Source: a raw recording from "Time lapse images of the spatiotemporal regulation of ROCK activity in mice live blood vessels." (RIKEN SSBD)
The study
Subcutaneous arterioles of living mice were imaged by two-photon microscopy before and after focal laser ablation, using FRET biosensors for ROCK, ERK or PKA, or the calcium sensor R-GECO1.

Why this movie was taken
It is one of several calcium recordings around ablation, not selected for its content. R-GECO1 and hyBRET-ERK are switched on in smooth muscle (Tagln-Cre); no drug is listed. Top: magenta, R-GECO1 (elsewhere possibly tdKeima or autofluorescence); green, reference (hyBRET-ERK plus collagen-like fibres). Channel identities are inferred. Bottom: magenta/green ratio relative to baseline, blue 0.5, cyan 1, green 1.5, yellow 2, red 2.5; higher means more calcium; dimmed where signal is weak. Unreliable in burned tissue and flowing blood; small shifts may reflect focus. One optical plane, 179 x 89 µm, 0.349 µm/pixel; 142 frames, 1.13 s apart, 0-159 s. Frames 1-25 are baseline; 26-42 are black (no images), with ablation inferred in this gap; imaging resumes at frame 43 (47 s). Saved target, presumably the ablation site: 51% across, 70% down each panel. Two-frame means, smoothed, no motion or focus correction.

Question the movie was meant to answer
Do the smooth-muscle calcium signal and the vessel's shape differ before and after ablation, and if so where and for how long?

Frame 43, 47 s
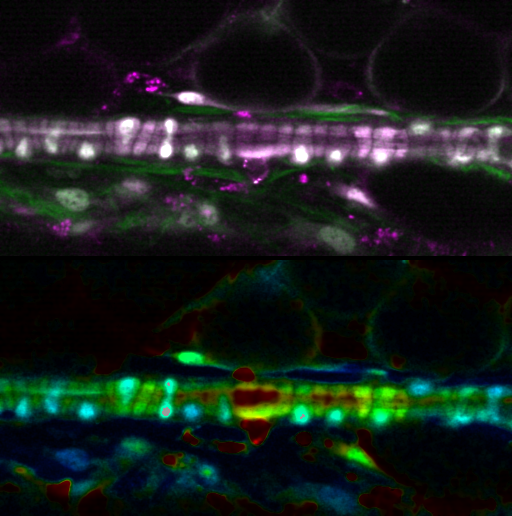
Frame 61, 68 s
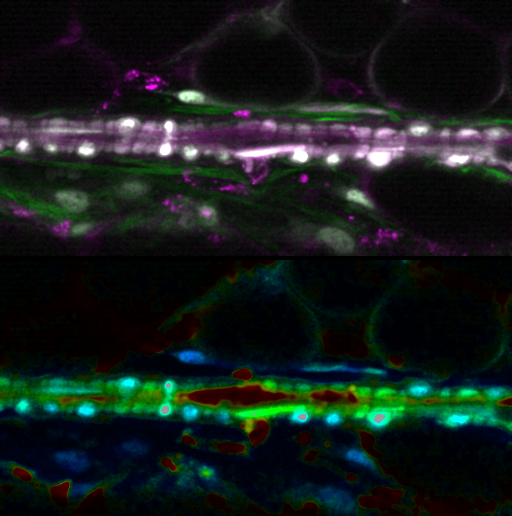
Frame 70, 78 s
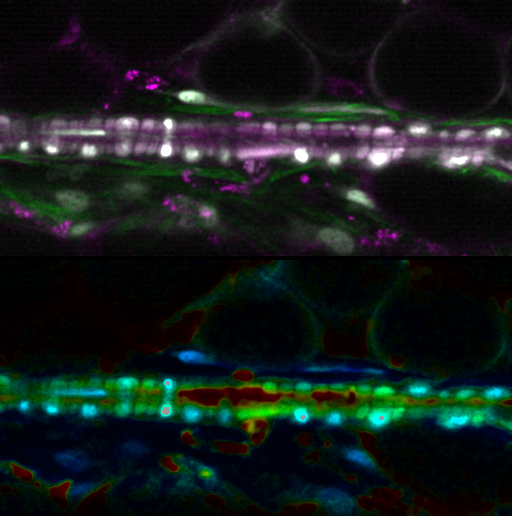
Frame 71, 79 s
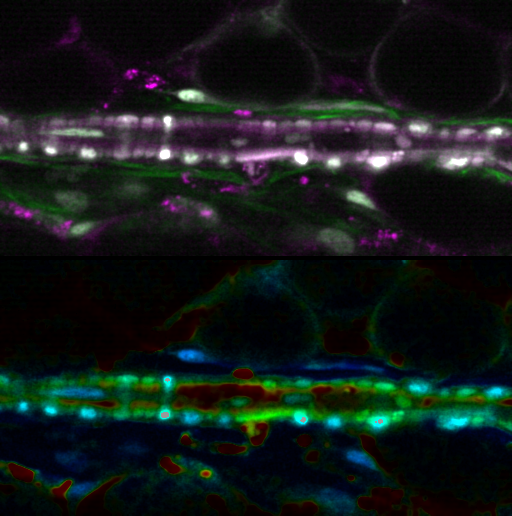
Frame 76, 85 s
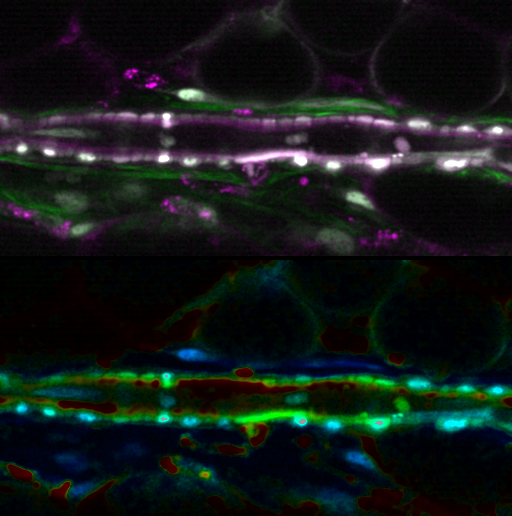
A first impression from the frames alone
Residual constriction is deepest where the calcium rise was weakest. Seen: at 47 s the R-GECO1 ratio is highest beside the lesion and in a neighbouring muscle block, and lower toward both ends. At 159 s the middle has regained about 75-90% of baseline width, the ends only about 65-75%. The stretch between lesion and block is already bulging open at 81-86 s, although it was among the highest in calcium. Established: force depends on calcium and on calcium sensitivity (ROCK, myosin phosphatase), and segments also differ in pressure and stiffness. Inference: strongly stimulated or injured muscle may lose force early, or locally released nitric oxide may relax it, while remote muscle stays calcium-sensitised. A ROCK signal spreading farther than the calcium signal would give this pattern. A plane tilted off the axis at the ends is the main alternative.

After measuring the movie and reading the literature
Uneven arteriole re-opening does not track calcium
After a laser injury this small artery looked narrower at the ends of the picture than beside the wound, but its width did not follow the calcium signal, none of three companion recordings showed the pattern and two showed the reverse, and the image plane probably cut the left end off-centre.

Three tests that this claim needs, a z-stack for true diameter and measurements of ROCK and nitric oxide, cannot be run here, and the one that can, repetition, came out against it: 0 of 3 companions.

The finding says that after laser injury an arteriole stayed narrowest where its muscle calcium had risen least. The width half is there in the imaged plane. Final width is 0.80-0.85 of baseline around the lesion, up to 0.89 a little to its left, and 0.63-0.79 in the outer segments. The calcium signal was raised 1.5-1.75 fold from the lesion to the neighbouring block and about 1.1-1.4 fold elsewhere, with some saturation at the peak.

The relation between the two is weak. The correlation along the vessel is +0.39, no more than expected when the calcium profile is shifted along it (p = 0.66); a cruder measure gave +0.63. The widest segments had ratios as low as the ends. The middle opened abruptly between frames 70 and 71, first widest left of the lesion rather than in the high-calcium stretch.

In 2 of 3 companions, 1a and 7b, the vessel stays narrowest at the lesion (0.72 and 0.81, against 1.21 and 1.11 far away), where the ratio is highest. In 6b the whole vessel ends wider than baseline. These widths also come from one plane, and tissue around 1a and 7b changed as much as in the main movie or more, so they are not free of the same error.

Could one plane have made the pattern? At the left end, probably in part. At equal measured radius, haze in the lumen is about 1.5-3 times higher there than elsewhere, and a mid-lumen nucleus fades as the vessel widens, as expected if the plane skims the vessel roof or floor. The nucleus may add to that haze. At the right end this test found no excess, so narrowing to 0.73-0.79 there may be real; that end tapers even at baseline.

Seen: uneven width in one vessel and no consistent link to calcium in four. Untested: the cause, including pressure, stiffness, ROCK and nitric oxide. The record does not mention segmental width and the source paper was not found. The nearest paper opened, on optogenetic arteriole constriction, reports little spread beyond the stimulated spots, not this mismatch. I judge the inverse relation not real as a general effect, and of low interest.

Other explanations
1) Wholly real, vessel-specific unevenness of tone, stiffness or pressure, about 35%. For: no haze excess at the right end; the right end already tapers at baseline (radius 8.6 um against about 11.5 um); the middle opens in one abrupt step while the extreme ends widen gradually, suggesting pressure-driven reopening. Against: haze excess and nucleus at the left end. Not tested: pressure or stiffness.

2) Remote calcium sensitisation (ROCK), or early force loss or nitric oxide near the lesion, the first reader's reading, about 5%. Against: reversed in 2 of 3 companions, 1a (near-lesion width 0.72 and ratio 1.93; far 1.21 and 1.39) and 7b (0.81 and 2.03; far 1.11 and 1.38), absent in 6b; widest main segments had low ratios. For: the end segments are indeed low in ratio and narrow. ROCK and NO untested.

3) Wrong ratio (saturation, burned-tissue signal, changed cell orientation), about 5% as main cause. It would weaken the calcium half only.

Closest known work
Nearest opened: PMC9481242 (passages), optogenetic constriction of brain arterioles. Same: focal, light-evoked arteriole constriction, with very limited spread beyond the stimulated spots. Differs: brain, no injury, no calcium-width mismatch.
PMC4188025 (passages): calcium and diameter in mouse ear arterioles; calcium and wall motion appear synchronised. Differs: spontaneous activity, no lesion.
PMC11406265 (not opened; abstract): capillary laser injury constricts upstream vessels. Differs: capillary target, sustained effect.
PMC11548655 (not opened; abstract): calcium-dependent ROCK activation in fibroblasts; a lead only.
Left as new: nothing established; only an untested mismatch in one vessel.

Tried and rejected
A half-maximum outer-edge width in linear intensity failed on dim walls. First tracing used wrong midlines for 6b and 1a and caught an adventitial cell in the main movie; discarded and redone (a check crashed). Nominal p-values of a check set aside because segments are autocorrelated. Raw haze rejected as a plane test, since it also rises at true narrowings; replaced by haze at matched chord radius, which supported off-centre cutting at the left but not at the right, so my earlier extension of that explanation to both ends was dropped. The right-hand end of 1a (overlapping or oblique walls) is not trusted as true diameter. Background match below 7b is partly affected by the lesion itself.

